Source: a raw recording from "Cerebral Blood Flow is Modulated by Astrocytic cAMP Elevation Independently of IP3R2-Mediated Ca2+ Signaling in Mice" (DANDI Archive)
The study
Astrocytes wrap the brain's blood vessels. The authors ask whether a rise in astrocytic cAMP changes vessel diameter, and whether this needs calcium release through the IP3 receptor type 2. In test mice, cortical astrocytes express bPAC, a bacterial enzyme that makes cAMP under blue light.

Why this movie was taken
It is one of many recordings, from the control group for the bPAC mice, and was not chosen for what it shows. Male C57BL/6j mouse, about 10 weeks, ketamine-xylazine anaesthesia; somatosensory cortex from above, one-photon macroscope. Left: fluorescence of a red astrocytic calcium indicator (brighter when calcium rises); vessels are dark and single cells are not resolved. Right: smoothed brightness change from the first 14 s (mid-grey none, white brighter, black dimmer; -20% to +20%). Blue light is on from 14.2 to 14.4 s; an even flash then is light leaking into the camera. The clip runs 0 to 89.4 s, 150 frames about 0.6 s apart, each averaging three raw frames, excerpted from a longer recording. Blood volume, movement and bleaching also alter brightness; motion and bleaching are uncorrected. Scale and any control virus are not stated; orientation may be rotated or mirrored.

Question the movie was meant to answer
Does a brief blue-light pulse change brightness over the cortex or its vessels in a control mouse, and if so when, where and in which direction?

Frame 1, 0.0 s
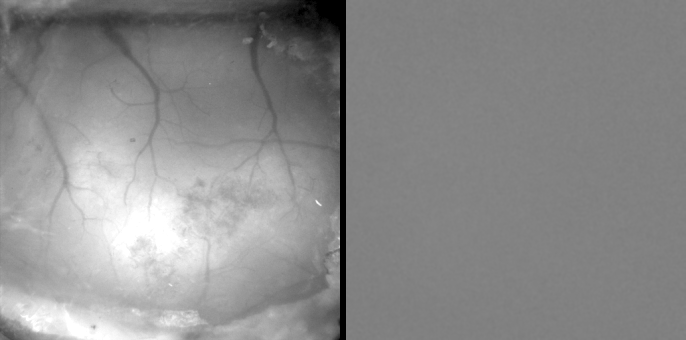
The astrocytes of this somatosensory cortex rest at baseline, with endfeet on the vessels that cross the surface. The pial vessels stand out because haemoglobin absorbs light: branching trunks taper into the cortex from a broad channel along one margin, probably a large vein or venous sinus. The red calcium indicator glows between them, strongest in one patch, which may reflect denser expression or uneven illumination rather than higher calcium.

From other work, astrocytes raise calcium largely by releasing it from the endoplasmic reticulum through IP3 receptor type 2, often when noradrenaline arrives. Ketamine-xylazine is known to damp this activity. Vessel calibre is set by smooth muscle and pericytes, which astrocytes may influence through their endfeet. In test mice, blue light makes bPAC produce cAMP in astrocytes. This control animal should lack that enzyme, so the coming pulse tests whether light alone, or spontaneous activity, shifts calcium or blood volume.

For now the cortex shows no regional departure from its own average: the change map is almost uniformly mid-grey, and neither vessels nor tissue stand out in it. No calcium wave or vessel response is detectable at this instant, although single cells are unresolved and small local events could be missed.

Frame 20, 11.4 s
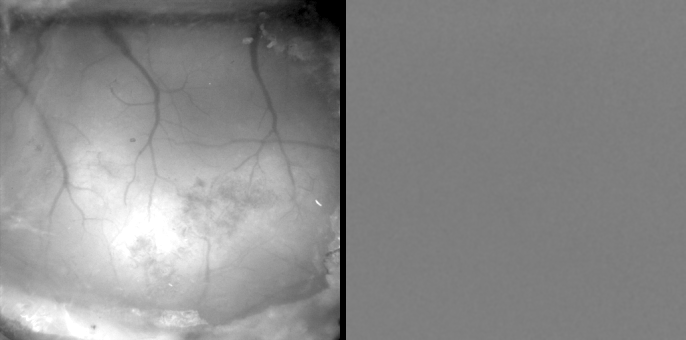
The cortex stays at rest through these 11 s before the pulse: the astrocytes show no calcium wave or regional rise, and the pial vessels keep the same course and apparent width. The signal drifts slightly dimmer, by about 1% through the middle of the cortex and only a few tenths of a percent at the margins. A drift that is small, smooth and deepest in the tissue carrying the indicator is more likely bleaching than a fall in astrocytic calcium. A rise in pial blood volume would probably trace the vessels, and no vessel pattern appears, but a diffuse rise in capillary blood could look the same.

This quiet fits anaesthesia that suppresses the noradrenaline-driven calcium surges known from awake mice, although brief events in single astrocytes or changes in fine vessels would be averaged away here. The stretch gives a steady reference, so a local or vessel-shaped change after the blue light would stand out against it, whereas a slow dimming would not by itself indicate a response.

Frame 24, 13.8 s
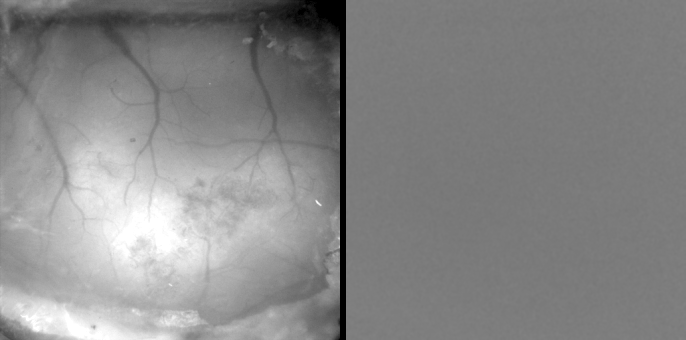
The cortex reaches the last moment before the blue light still at rest: the astrocytes show no calcium wave, and the pial trunks and their branches keep their course and apparent width. The change map has darkened by only a shade more, perhaps slightly more over the middle of the cortex than toward the large vessel along the margin, with no vessel outline and no sharp front.

Continued bleaching probably explains most of this, since the indicator would fade fastest where excitation is strongest. A small fall in astrocytic calcium or a diffuse rise in capillary blood volume could add to it, and brightness alone cannot separate them. Whatever the cause, this slight dimming precedes the pulse, so if it simply carries on afterward at the same pace it should not be counted as a response to light.

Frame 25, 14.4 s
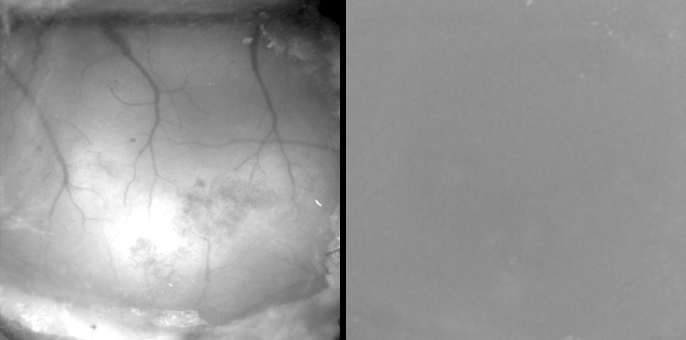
The cortex is receiving the blue-light pulse, and nothing in this frame needs a cellular response to explain it. The whole change map lifts by a few percent in one 0.6 s step, over tissue, vessels and the non-cortical margins alike, as expected from blue light leaking into the camera. The few brighter specks lie mostly on reflective material near the edge of the window, so they are probably scattered light rather than active astrocytes.

In other work, calcium release through IP3 receptors in astrocytes usually takes a second or more to build and starts in patches or spreads. A cAMP effect would need bPAC, which this control should lack. The pial trunks and branches keep their course and apparent width, and smooth muscle would hardly have had time to change them. A small early calcium rise could hide beneath the flash, so the informative test is whether any brightening outlasts the light.

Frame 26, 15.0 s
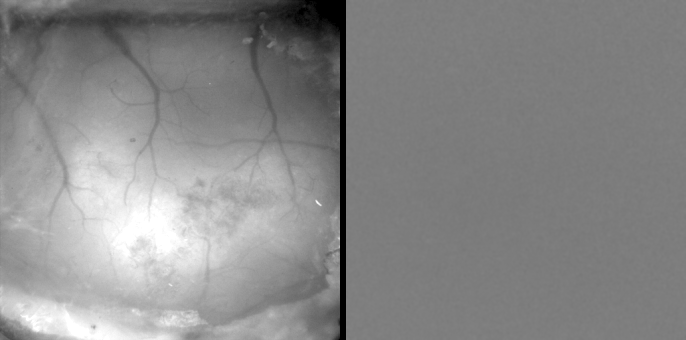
[15.0 s] The cortex shows no response that outlasts the light: within one frame of the pulse ending, the whole change map falls back to about its pre-pulse shade, near mid-grey, with no patch, front or vessel outline left behind. The bright specks near the window edge vanish too, which supports scattered light rather than active astrocytes. Calcium released into astrocytes has to be pumped back into the endoplasmic reticulum or out of the cell, which in other work takes seconds, so a real rise should have lingered as a local glow.

The pial trunks and branches keep their course and apparent width. This rules out only a large, immediate effect: astrocytic calcium can peak several seconds after a trigger, and smooth muscle needs about a second or more to change calibre visibly. A delayed change in calcium or blood volume, whether caused by light or spontaneous, remains possible.

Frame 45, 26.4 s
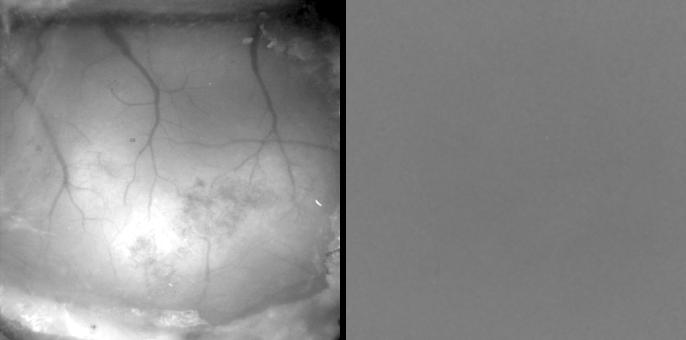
The cortex stays at rest through the 12 s after the pulse, the window in which a delayed astrocytic calcium rise would most plausibly emerge. In two bPAC mice of this study, given a longer 1 s pulse, the same signal peaked within 4 s of light onset and was still well raised at this time. Here no patch brightens and no front spreads, as expected if these astrocytes lack bPAC.

Vessels need separate care. In other work, sufficiently strong blue light alone relaxed arteriolar smooth muscle in opsin-free mice under ketamine-xylazine, without raising astrocytic calcium or changing vein width (PMC5290324). The pial trunks keep their width here, but two of them now fade slightly less than the tissue beside them, by about 0.15%, visible only when frames are pooled. Less bleaching over blood-filled vessels would do this, and so would slightly less or better oxygenated blood.

The tissue dims gradually, more through the middle of the cortex than toward the large marginal vessel. The pace is, if anything, slower than before the pulse, so continued bleaching remains the likeliest cause, with a slow calcium fall or more capillary blood possible.

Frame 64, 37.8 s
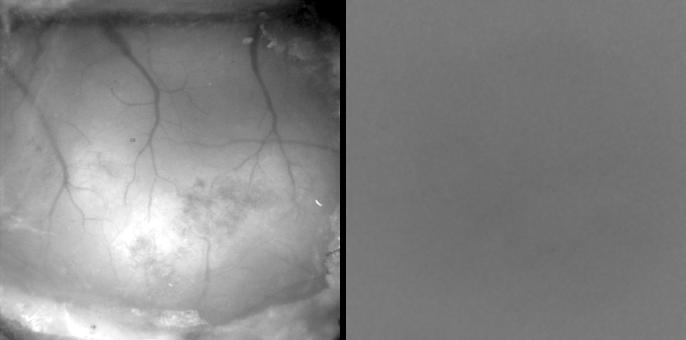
The cortex stays at rest out to about 23 s after the light: the astrocytes show no regional calcium rise, and the pial trunks keep their course and apparent width. Two trunks continue to fade slightly less than their surroundings, by about 0.2%, a difference that is building slowly rather than rising and recovering like a vessel reaction.

The tissue is now nearly 3% below baseline through the middle of the cortex but only about 1% toward the large marginal vessel. The fade is not perfectly even in time: it quickened near 31 to 33 s, when the whole field lost about half a percent. The margins outside the cortex dipped too, so this step probably includes a change in illumination or in general blood volume, not astrocytic calcium alone. Bleaching remains the likeliest cause of the underlying trend, strongest where excitation and indicator dominate the signal. A slow fall in resting calcium or a diffuse rise in capillary blood cannot be excluded. The continued absence of a calcium rise makes a late light-evoked response less likely, at least at the scale resolved here.

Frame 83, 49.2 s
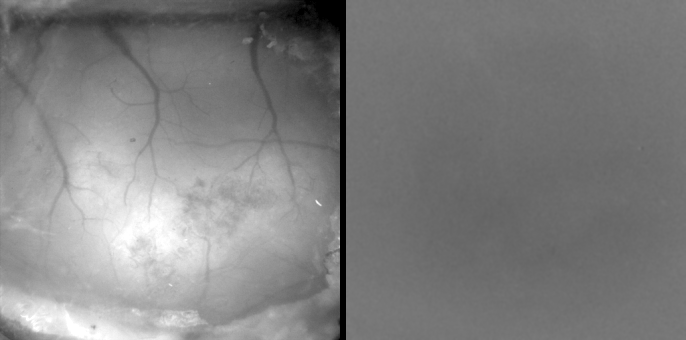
The cortex stays at rest out to about 35 s after the light. The astrocytes show no patch or wave of raised calcium, and the pial trunks and fine branches keep their apparent width. The tissue fades by only about another 1%, still deepest through the middle of the cortex and shallowest toward the large marginal vessel, so the same slow process seems to be continuing, most likely bleaching.

A barely lighter trace lies along the middle pial trunk and its neighbour in the change map. It is faint in any one frame, but pooled over several frames these trunks sit about 0.3% above the tissue beside them, more than before. Their widths do not narrow to match, so this is weak evidence for constriction. A vessel could look spared simply because less of its signal comes from bleaching indicator. A slow fall in resting astrocytic calcium or more capillary blood could still contribute to the broad fade. Nothing here ties either change to the pulse.

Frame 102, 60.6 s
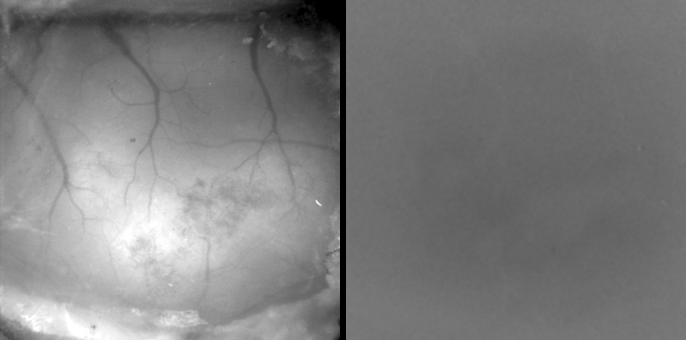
The cortex stays at rest out to about 46 s after the light: the astrocytes show no regional calcium rise or spreading wave, and the pial trunks and branches keep their apparent width. The lighter traces along the middle trunk and its neighbour look intermittent in single frames, yet in pooled frames they hold at about 0.3% above the adjacent tissue. They are therefore a small lasting difference. The tissue shows no measurable displacement, so movement does not explain them. Less bleaching over the blood-filled vessels fits better, although slightly less or better oxygenated blood remains possible.

The broad fade deepens a little further, still strongest through the middle and lower cortex and weakest toward the large marginal vessel. Its darker areas have soft borders and do not follow the vessel branches. Bleaching remains the likeliest cause, with a slow fall in resting calcium or a diffuse rise in capillary blood volume still possible. Nothing new ties the fade to the pulse, as expected if these astrocytes lack bPAC.

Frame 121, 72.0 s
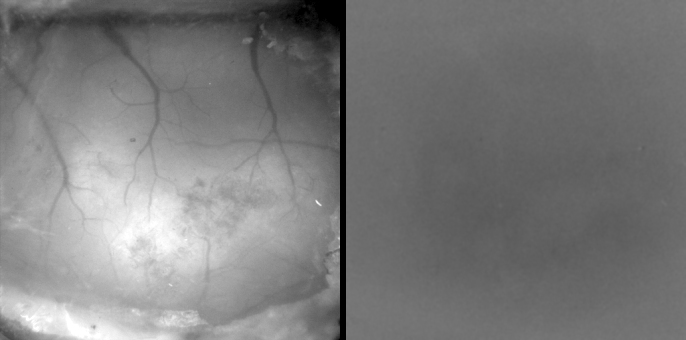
The cortex stays at rest out to almost 58 s after the light. The astrocytes show no regional calcium rise or spreading front, and the pial trunks and branches keep their course and apparent width. Because the large trunks are probably veins, their steadiness says little about smooth muscle tone in the arterioles.

The tissue fades by somewhat under another 1%, to about 5% below baseline in the middle of the cortex, still least toward the large marginal vessel. Across the cortex the fade is deeper where the indicator signal is brighter, as expected if indicator bleaches over a background that does not. Within the faded area a softly lighter island persists roughly over the dark, mottled tissue, and it fits the same rule: astrocytes there may carry less indicator, or blood may mask it, so bleaching removes a smaller share of the signal. Which of these applies is a guess. A slow calcium fall or diffuse blood-volume rise remains possible, but a fade that began before the pulse and has not recovered is poor evidence of a light response.

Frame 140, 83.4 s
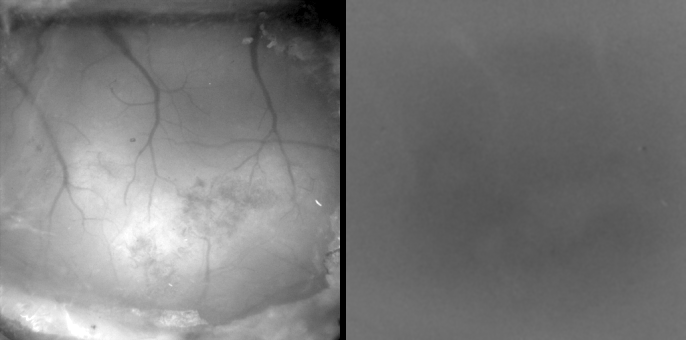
The cortex still shows no calcium wave or regional rise 69 s after the light. The broad fade deepens by about another 1%, most of it after about 79 s, and the margins outside the cortex dip in the same seconds. Bleaching is still the likeliest trend, with a shared change in illumination or general blood volume probably added to it.

Faint lighter streaks follow the middle trunk and the neighbouring trunk in the change map, now about 0.4 to 0.5% above the tissue beside them. The difference has built up gradually; its frame-to-frame wobble is much smaller, and the trunks' width holds to within about 3%. The tissue is not measurably displaced, so movement is an unlikely cause. Blood-filled vessels may simply lose less signal to bleaching, while slightly less or better oxygenated blood could also brighten them.

These trunks appear to run into the large marginal channel, so they are probably veins. Veins carry little smooth muscle, which makes them weak reporters of arteriolar tone. With such a slow course, no measured narrowing and no bPAC expected, a light-evoked constriction is unlikely.

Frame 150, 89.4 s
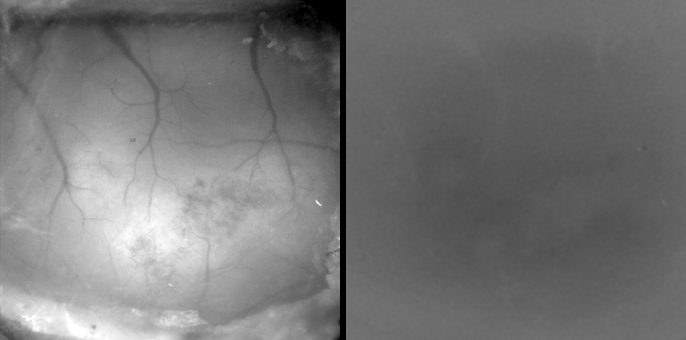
The cortex ends the clip much as it began, with no calcium wave or regional rise 75 s after the light. The astrocytes' signal loses a further 0.7% or so in the middle of the cortex in these last 6 s, a little faster than the average pace, and ends about 7% below baseline there against about 3% toward the large marginal vessel. Bleaching is still the likeliest main cause, with blood volume or illumination adding to the unevenness in time.

The lighter streak follows the middle trunk into its lower stretch and stands close to 0.5% above the adjacent tissue, as does the neighbouring trunk. Neither trunk narrows clearly, and the tissue has not shifted, so this best fits vessels that lose less signal to bleaching. Slightly less or better oxygenated blood remains possible, but a sustained constriction is not shown.

Overall, the blue light left only the brief camera flash, with no later regional calcium rise or change in trunk width that can be tied to it. This is the result expected without bPAC, although single-cell events, small calibre changes and arteriole responses would escape, and one recording cannot exclude a weak effect of light.

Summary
Cortical astrocytes enclose blood vessels with their endfeet, and from other work their calcium and cAMP may influence the smooth muscle and pericytes that set calibre. In this anaesthetised control mouse the system stayed at rest. Before the pulse (0 to 13.8 s), the astrocytes showed no regional calcium rise and the pial vessels held their course, while the signal began to fade, most through the middle of the cortex. At 14.4 s the whole map rose by about 3 to 5%, tissue and non-cortical margins alike, and by 15.0 s it had fallen back, as light leak does and a calcium event would not. From 15.0 to 89.4 s no calcium wave appeared, trunk widths held to within about 3%, and the tissue was not measurably displaced. The signal kept fading, to about 5 to 7% below baseline over the central cortex and about 3% at the large marginal vessel, probably through bleaching. Quicker spells near 31 to 33 s and after 79 s also touched the margins, so blood volume or illumination probably adds to it; falling resting calcium could too. Two pial trunks gradually became lighter than the tissue beside them, detectably by about 26 s and by almost 0.5% at the end.

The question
In this mouse, blue light produced no detectable regional change attributable to astrocytes or to the width of the large vessels. The only change clearly locked to the pulse is the brightening at 14.4 s, gone at 15.0 s, which is explained by light leak. The comparison is telling: in two bPAC mice of the same study, given a longer 1 s pulse, the signal rose by roughly 30 to 70% within 4 s, and vessels stood out as darker lines. Here the fade began before the pulse and did not quicken at it, and three other control recordings faded by a similar 4 to 6%. The vessel streaks built up slowly without a distinctive step at the pulse, and similar ones appear in the other controls, so they are not a convincing response. The movie therefore answers clearly for large regional calcium effects, but only partly for vessels. Sufficiently strong blue light alone can dilate arterioles in opsin-free mice under this anaesthesia while leaving vein width unchanged (PMC5290324), and the trunks seen here are probably veins. Single-cell calcium, small calibre changes and anything beneath the flash would also escape, and there is no unstimulated recording for comparison.

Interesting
1. The pial trunks became relatively lighter over more than a minute. Vessels may lose less signal to bleaching, or carry slightly less or better oxygenated blood; movement is unlikely. I am confident of the streaks, but not of their cause. Measured arteriole and vein diameters and haemoglobin reflectance imaging, with and without blue light, would separate these.

2. The fade was deepest through the middle and lower cortex and weakest toward the large marginal vessel, and broadly tracked how bright the indicator was. A second recording of the same mouse, with a 1 s pulse, shows nearly the same pattern. This favours bleaching of indicator over an unbleached background, although regional blood volume could add to it. Recordings without blue light, at different excitation powers and with a calcium-insensitive red protein, would test it.

3. A softly lighter island lay roughly over dark, mottled tissue, already present in pooled frames by about 26 s. That tissue may have dense superficial vessels, old blood or injury from surgery or injection, which could alter indicator expression and astrocyte reactivity. I have low confidence in the cause. Two-photon imaging, followed by GFAP and iron staining at the same site, would show which.

